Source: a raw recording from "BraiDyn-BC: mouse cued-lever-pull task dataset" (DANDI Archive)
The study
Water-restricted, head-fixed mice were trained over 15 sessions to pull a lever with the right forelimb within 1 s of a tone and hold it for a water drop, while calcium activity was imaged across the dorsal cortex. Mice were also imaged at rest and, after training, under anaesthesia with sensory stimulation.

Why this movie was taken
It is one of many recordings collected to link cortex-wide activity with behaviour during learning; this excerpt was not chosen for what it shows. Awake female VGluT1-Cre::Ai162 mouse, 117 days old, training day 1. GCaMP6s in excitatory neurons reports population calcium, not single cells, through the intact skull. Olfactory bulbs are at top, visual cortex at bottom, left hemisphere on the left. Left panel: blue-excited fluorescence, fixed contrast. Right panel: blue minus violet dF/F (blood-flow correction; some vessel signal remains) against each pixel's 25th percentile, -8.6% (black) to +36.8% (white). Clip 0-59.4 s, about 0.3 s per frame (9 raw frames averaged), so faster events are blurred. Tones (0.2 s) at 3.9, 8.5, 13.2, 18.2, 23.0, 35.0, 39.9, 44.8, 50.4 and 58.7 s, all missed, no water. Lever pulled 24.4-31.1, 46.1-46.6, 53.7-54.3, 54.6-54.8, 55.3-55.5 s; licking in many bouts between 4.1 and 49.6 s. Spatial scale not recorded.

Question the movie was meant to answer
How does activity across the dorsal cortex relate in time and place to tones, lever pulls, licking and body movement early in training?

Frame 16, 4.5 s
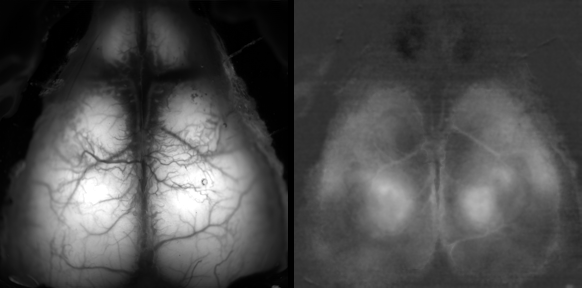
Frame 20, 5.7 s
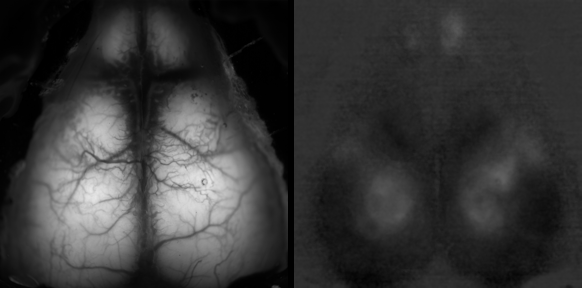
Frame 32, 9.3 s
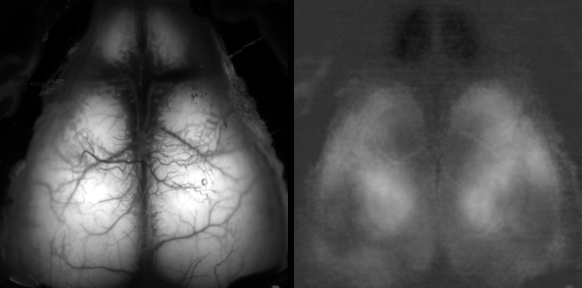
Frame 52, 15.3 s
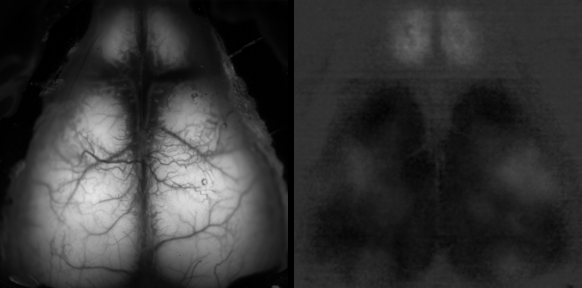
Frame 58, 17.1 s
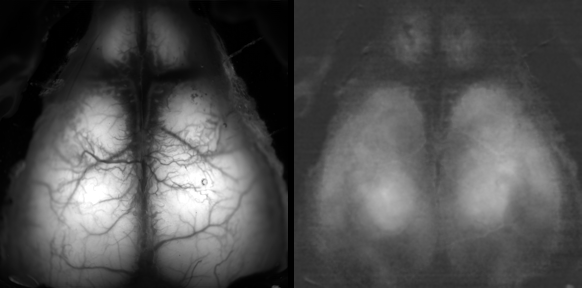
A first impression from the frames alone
Both olfactory bulbs fall below baseline whenever the quiet frontal and lateral state appears. Seen: the bulbs are dark at 3.3, 8.4, 42.3, 44.1 and 52.5 s. In each case frontal cortex, a lateral zone or both are slightly raised, limb and posterior cortex is low, and the body is mostly still. The bulbs are bright in visual-weighted or post-burst states (27.0-30.3, 37.2-40.5, 55.8-56.4 s). Established: sniffing drives bulb input, and fast sniffing often goes with whisking. If the frontal and lateral pair means whisking, low bulbs are the opposite of what sniff-whisk coupling predicts. Inference: the state may be quiet wakefulness with slow breathing and internally generated frontal-barrel activity, or bulb excitation may be actively suppressed.

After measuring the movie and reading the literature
Olfactory bulb signal sinks when the mouse stills
In six one-minute recordings from four awake mice, calcium signal in the olfactory bulbs was higher when the body moved and lower in still moments when front-and-side cortex stood out; in the clip in question movement could account for this pairing, but in four of the six some of it remained after allowing for movement, and the cause was not tested.

Untested first: airflow, whiskers and pupil were not in these files, so the cause of the bulb signal is inference, and movement is known only in 2 s bins.

What the reader saw is there. At all five named frames both bulbs are 3 to 7% below baseline, in the blue channel as well as the corrected one, with flat background. Of the most state-like fifth of frames 82% have bulbs below zero, against 9% of the rest. Under a strict definition the clip has three episodes, all with low bulbs.

'Below baseline' says less than it seems. Baseline is each pixel's 25th percentile in the clip, so about a quarter of frames lie under it in all six movies, and the bulb trace has shallow dips and tall rises. A resting level with bouts of activity fits as well as suppression.

Bulbs follow movement in six of six movies (rho 0.30 to 0.72). In the main clip, removing movement takes the bulb-state relation from -0.50 to -0.19, no better than shifted data. Bulbs also dip there without frontal rise, near 34-35 s. In one mouse sitting still for 14 s bulbs are flat while cortex swings widely, so low bulbs do not need this state.

The other movies support the pairing in five of five but break 'whenever': in this mouse's rest session one of eight strict episodes has raised bulbs. They also speak against stillness as the whole story. With four movement lags removed, the state relation persists in four of six movies, and movement explains only 18 and 30% of bulb variance in two. Coarse movement measurement or a further state signal could leave that remainder; I cannot separate them.

I therefore favour a shared movement or arousal state as the main cause, at about 65%, with breathing a plausible but untested driver. Quiet wakefulness, the reader's first option, is supported; active suppression has no direct evidence. Calling the pattern whisking, and so paradoxical, rests on an untested label: running hyperpolarises barrel cortex in published voltage imaging (PMC5883328).

The nearest paper is the source itself, which says bulb traces closely match pupil dilation (PMC12307678). What is left is the pairing with the frontal-lateral map. Relative to the rest of cortex, medial frontal signal opposes the bulbs in five of six movies, but under stricter controls in three or four, with the main clip just short, and frontal signal alone does not. The released pupil and face video over full sessions could settle it.

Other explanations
1. A state signal beyond gross movement (arousal, breathing, whisking or real frontal-bulb antagonism) adds to the pairing: about 30%. For: residuals in 4 of 6 movies. Against: movement in 2 s bins leaves residuals by itself; absent in the main clip and rec_16130885.
2. Active suppression of bulb excitation in this state: about 7%. For: residuals above. Against: bulbs reach the same level without the state, and one strict episode has raised bulbs. No inhibition was measured.
3. The pattern is whisking, making low bulbs paradoxical: about 10%. For: barrel and frontal areas serve the whiskers (established). Against: body movement is low, the lateral zone is dark in the movement-bout frames viewed, and voltage imaging shows barrel cortex hyperpolarised by running (PMC5883328). Untested: whisking without body movement.
4. Blood, motion or display artefact for the fluctuation: under 5%; blue alone shows it, background is flat. 'Below baseline' itself is largely set by the percentile baseline.

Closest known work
Nearest: PMC12307678 (opened): same data, bulb follows pupil around lever pulls. Left over: the pairing of low bulbs with the frontal-lateral map in stillness.
PMC5883328 (opened): widefield voltage; running depolarises limb cortex and hyperpolarises barrel cortex. Same polarity for limb and barrel; no bulb measurement in the passages read.
PMC6030445 (opened): spontaneous fast sniffing without odour depolarises some mitral/tufted cells and hyperpolarises others. Single cells of mixed sign, so it does not predict the sign of our population signal.
PMC3610170 (opened): awake mitral/tufted calcium is predicted by sniff timing; it also cites attenuation at high sniff rates, which goes against a simple 'more sniffing, more signal'.
PMC7378796 (opened): bulb cells lock to sniffing without odour; no cortex.
PMC8007577 (abstract only): quiet waking has its own respiratory drive of brain field potentials.
Nine searches found no paper comparing bulb calcium with the dorsal-cortex map across stillness and movement; that is not proof of absence.

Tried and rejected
Blood signal: inferred violet near flat at the dips. Camera offset: dips keep their sign at offsets 0, 800, 1593. Stillness as the whole explanation: not upheld across movies, since the state relation survives four movement lags in 4 of 6. Raw frontal against bulb: no opposition in the main clip (+0.27). Mean removal as the source of frontal-bulb opposition: not supported by bulbs swapped between movies. Not run: order of bulb fall and state onset (0.3 s frames, slow GCaMP6s); full sessions; pupil, sniffing, whisking. ROIs in other movies were placed by eye. Projection, averaging and excerpting: nine raw frames averaged per frame blur breathing-rate events, so only slow envelopes are seen; one-photon imaging through skull mixes depths and scattered light, but scatter would make neighbouring bulb and frontal signals agree, not oppose; a 60 s excerpt sets the baseline and so manufactures 'below baseline', and gives only 3 strict episodes.

